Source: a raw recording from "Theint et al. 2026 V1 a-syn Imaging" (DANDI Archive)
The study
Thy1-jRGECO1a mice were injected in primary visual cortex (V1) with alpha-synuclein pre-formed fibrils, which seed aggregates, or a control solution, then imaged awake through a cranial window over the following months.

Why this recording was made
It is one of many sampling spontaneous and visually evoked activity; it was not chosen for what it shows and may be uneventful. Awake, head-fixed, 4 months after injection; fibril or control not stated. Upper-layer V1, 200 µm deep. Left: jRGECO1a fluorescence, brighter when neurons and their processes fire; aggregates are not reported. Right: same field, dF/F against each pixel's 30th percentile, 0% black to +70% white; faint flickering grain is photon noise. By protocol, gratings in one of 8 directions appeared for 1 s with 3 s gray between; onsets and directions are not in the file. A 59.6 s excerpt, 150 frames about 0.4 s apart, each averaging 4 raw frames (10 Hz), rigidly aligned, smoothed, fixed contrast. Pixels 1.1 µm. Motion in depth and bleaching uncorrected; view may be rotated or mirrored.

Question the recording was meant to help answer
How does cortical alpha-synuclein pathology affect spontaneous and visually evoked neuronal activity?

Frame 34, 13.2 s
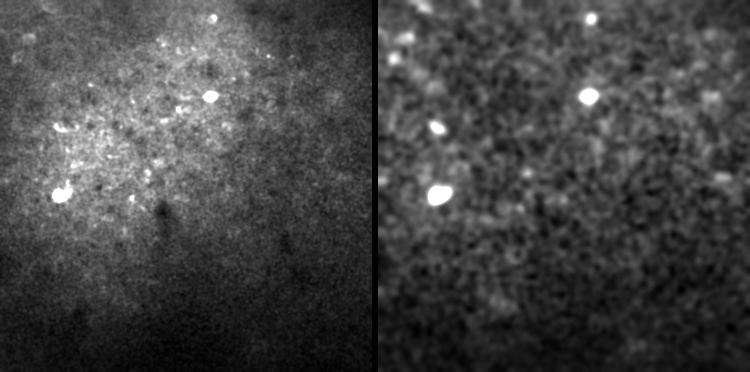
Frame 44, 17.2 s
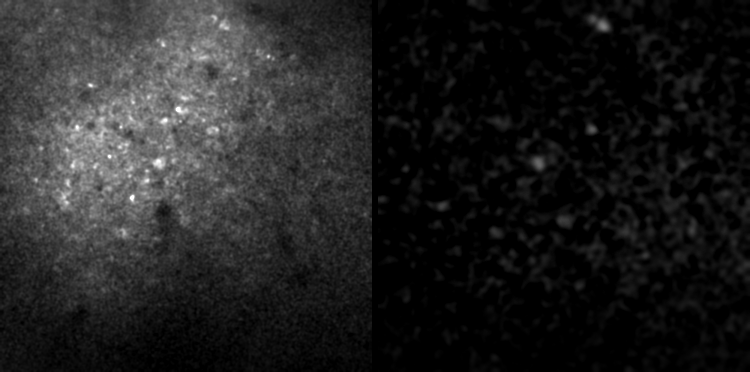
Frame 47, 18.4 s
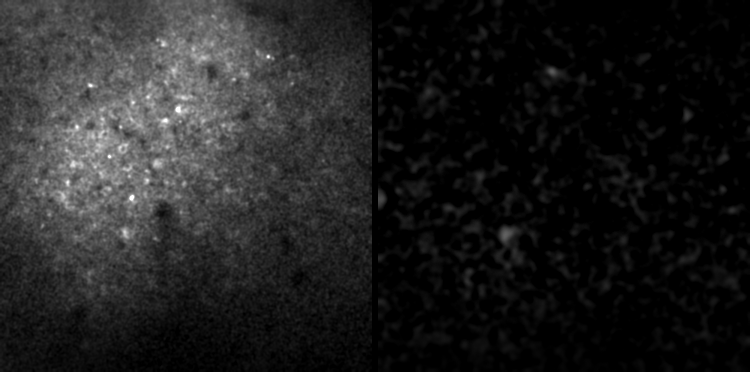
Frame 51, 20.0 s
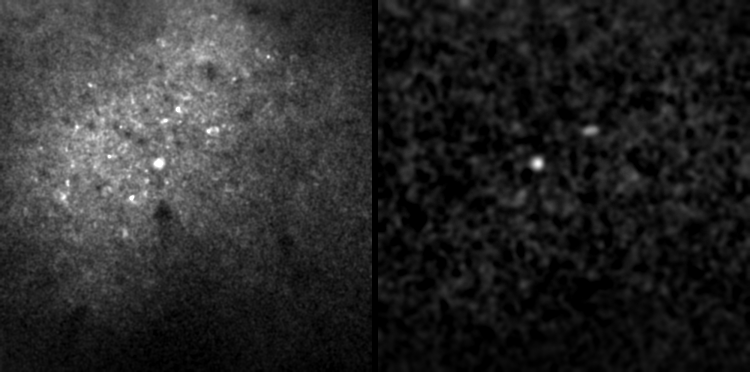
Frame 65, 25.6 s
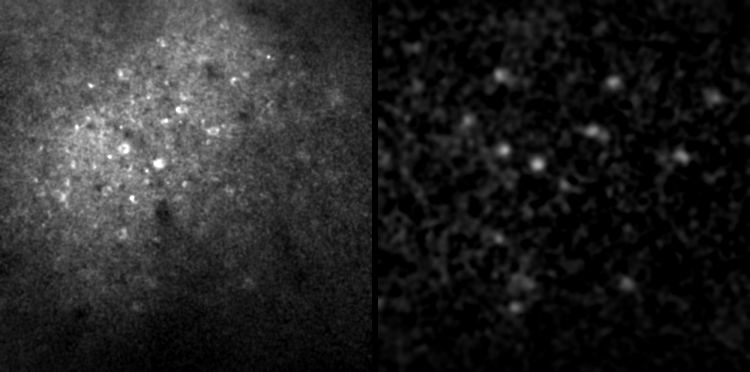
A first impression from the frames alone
Two different kinds of population event: neuropil-dominated and soma-dominated. Seen: at 13.2 s the neuropil brightens across the field, with a few saturating somata. At 25.2-25.6 s about ten moderate somata light up, including cells in dim cortex outside the cluster, while the neuropil rises little and is already dark at 25.6 s. The prominent cells also differ: outer-side, upper ring-shaped and flank cells in the first; central, inner ring-shaped and upper-edge cells in the second. Both begin about 2 s after a regular response. Inference: the first may reflect strong long-range or arousal-linked input to axons and dendrites, the second reactivation of a local assembly. The notes call both broad co-activations and do not separate them.

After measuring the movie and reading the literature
Two unlike bursts, but not two kinds
In one minute of mouse visual cortex activity, two bursts used different cells and differed in background glow, but with the other 19 bursts measured they fit one loose trend about as well as two kinds, and one of the two carries nearly all the evidence for a split.

First, what could not be tested: running, pupil, grating times, raw motion shifts and the remaining 900 of 1500 raw frames. What caused either burst is unknown.

Calcium imaging of visual cortex shows cell bodies and, between them, a haze from axons, dendrites and out-of-focus cells. The first reader proposed two kinds of burst: mostly haze at 13.2 s, mostly cell bodies at 25.2 s.

The contrast is partly there. Background rose 21% at 13.2 s and 6.5% at 25.2 s. The cells differed: 21 and 15 of 122 were active, none shared, against 2.6 expected (P 0.048). But 13.2 s was not poor in cells; its summed somatic signal was also larger, 7.1 against 5.0. At stricter thresholds the counts tie. Background per somatic signal remains 2.3 times higher there. Stray light, a laser change and lateral motion are unlikely; a small depth shift is possible, since image correlation was lowest at that frame. Display clipping could exaggerate the contrast; averaging could not create it.

Are there two kinds? Over 21 events, background goes with recruitment (Spearman 0.63 to 0.71). The two bursts lie on opposite sides of the trend in all six settings. Yet picking the extremes of 21 events explains much: by cell count, a one-group simulation gives values as extreme with P 0.31 and 0.58. By somatic sum 25.2 s remains unusually low (P 0.047). Every two-group preference in this movie disappears when that one event is dropped. Groups less than about 4 SD apart would often be missed.

Other movies do not settle it. Log ratios favour one group in 5 of 5. Residuals favour two in 3 of 5, and not through one or two points, but the underlying trend is weak or absent in 3 of 5. So the graded relation is claimed for this clip only. One similar low-background burst occurs in 1 of 5.

The 'local assembly' reading is not supported: the 25.2 s cells are no closer together than chance. Both bursts resemble other moments above chance, so reactivation does not separate them. Six of ten off-rhythm peaks fall 2.0 s after the usual response, hinting at a late response like that after flashes (PMC4537103), but the bin was chosen afterwards and other movies disagree.

That neuropil and somata are coupled yet separable in V1 is published (PMC5519560). The source paper could not be opened. I conclude that the contrast is real, two kinds are not shown, and interest is low.

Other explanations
Two real event classes (long-range or arousal input against local assembly): about 10%. For: 0 shared cells; 25.2 s low by somatic sum; opposite sides of the trend. Against: one example (1 of 21 events) carries the split, 13.2 s is not poor in cells, and the 25.2 s cells are not local: median pair distance 139 px, chance range 116-173. Reactivation has slight support: frame 64 resembles frames at 26.4 s (r 0.51) and 5.2 s (0.44) above the 0.37 chance limit, but frame 34 likewise resembles 50.0 s (0.47) and 51.2 s (0.45) against 0.39, so it does not separate the two. 
Off-grating events carry less background per somatic signal than grating responses: about 20%, compatible with the best account. For: P 0.008 to 0.018 by sum in 6 of 6 settings. Against: P 0.036 to 0.30 by count, below 0.05 in 2 of 6; only 6 off-phase events, and 13.2 s goes the other way. 
Late response locked to the preceding grating: about 25%, compatible. For: 6 of 10 off-phase background peaks fall in one bin, 2.0 s after the usual response bin (P 0.001); a local bump in 11 of 15 cycles (P 0.015). Against: bin chosen after seeing the data, five offsets tried in six movies, a spontaneous movie gave P 0.010, and only 1 of 3 other grating movies has a bump, at 2.4 s. 
Depth motion or laser change at 13.2 s: about 5%. For: lowest image correlation of 150 frames. Against: small lateral shift, unequal gain of fixed structure and background.

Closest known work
Nearest: PMC5519560 (opened): layer 2/3 of mouse V1, drifting gratings, two-photon. Neuropil is strongly driven, more reliable than somata and coherent over 200 µm; it is not the linear sum of nearby cells, and the cell-to-neuropil ratio changes with contrast and brain state. Same: the two signals are coupled yet separable. Differs: other indicators, no sorting of single events. Left as new: only one low-background event. 
PMC8376248 (opened): different V1 ensembles, overlapping between spontaneous and evoked activity. Differs: neuropil used for correction in the passages read. 
PMC4537103 (opened): late V1 depolarisation about 0.4 to 2.0 s after a flash, preferentially reactivating flash-driven cells. Differs: flashes, not 1 s gratings. 
PMC8643497 (opened): fibril-seeded mice, somatosensory cortex, higher correlations during whisking; neuropil only subtracted. 
PMC7963484 (abstract only): two kinds of spontaneous event in developing V1; different age and criterion.

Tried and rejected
Two-group mixtures: the answer depends on event list and residual type; in the main movie it rests on 25.2 s. My earlier reading that the other movies' two-group fits come from one or two points each was tested and is wrong. Calling 25.2 s a robust outlier was narrowed: it holds by somatic sum, not by count, once choosing the extreme of 21 is allowed for. Spatial map of background: r with mean grating map 0.36 at 13.2 s and -0.02 at 25.2 s, but 0.07 at 39.2 s, a large grating-phase frame, so not diagnostic. Half-cycle bump as a late response: not consistent across movies. First motion script failed, replaced. Thresholds 3-5 SD, three cell lists and two masks were varied.

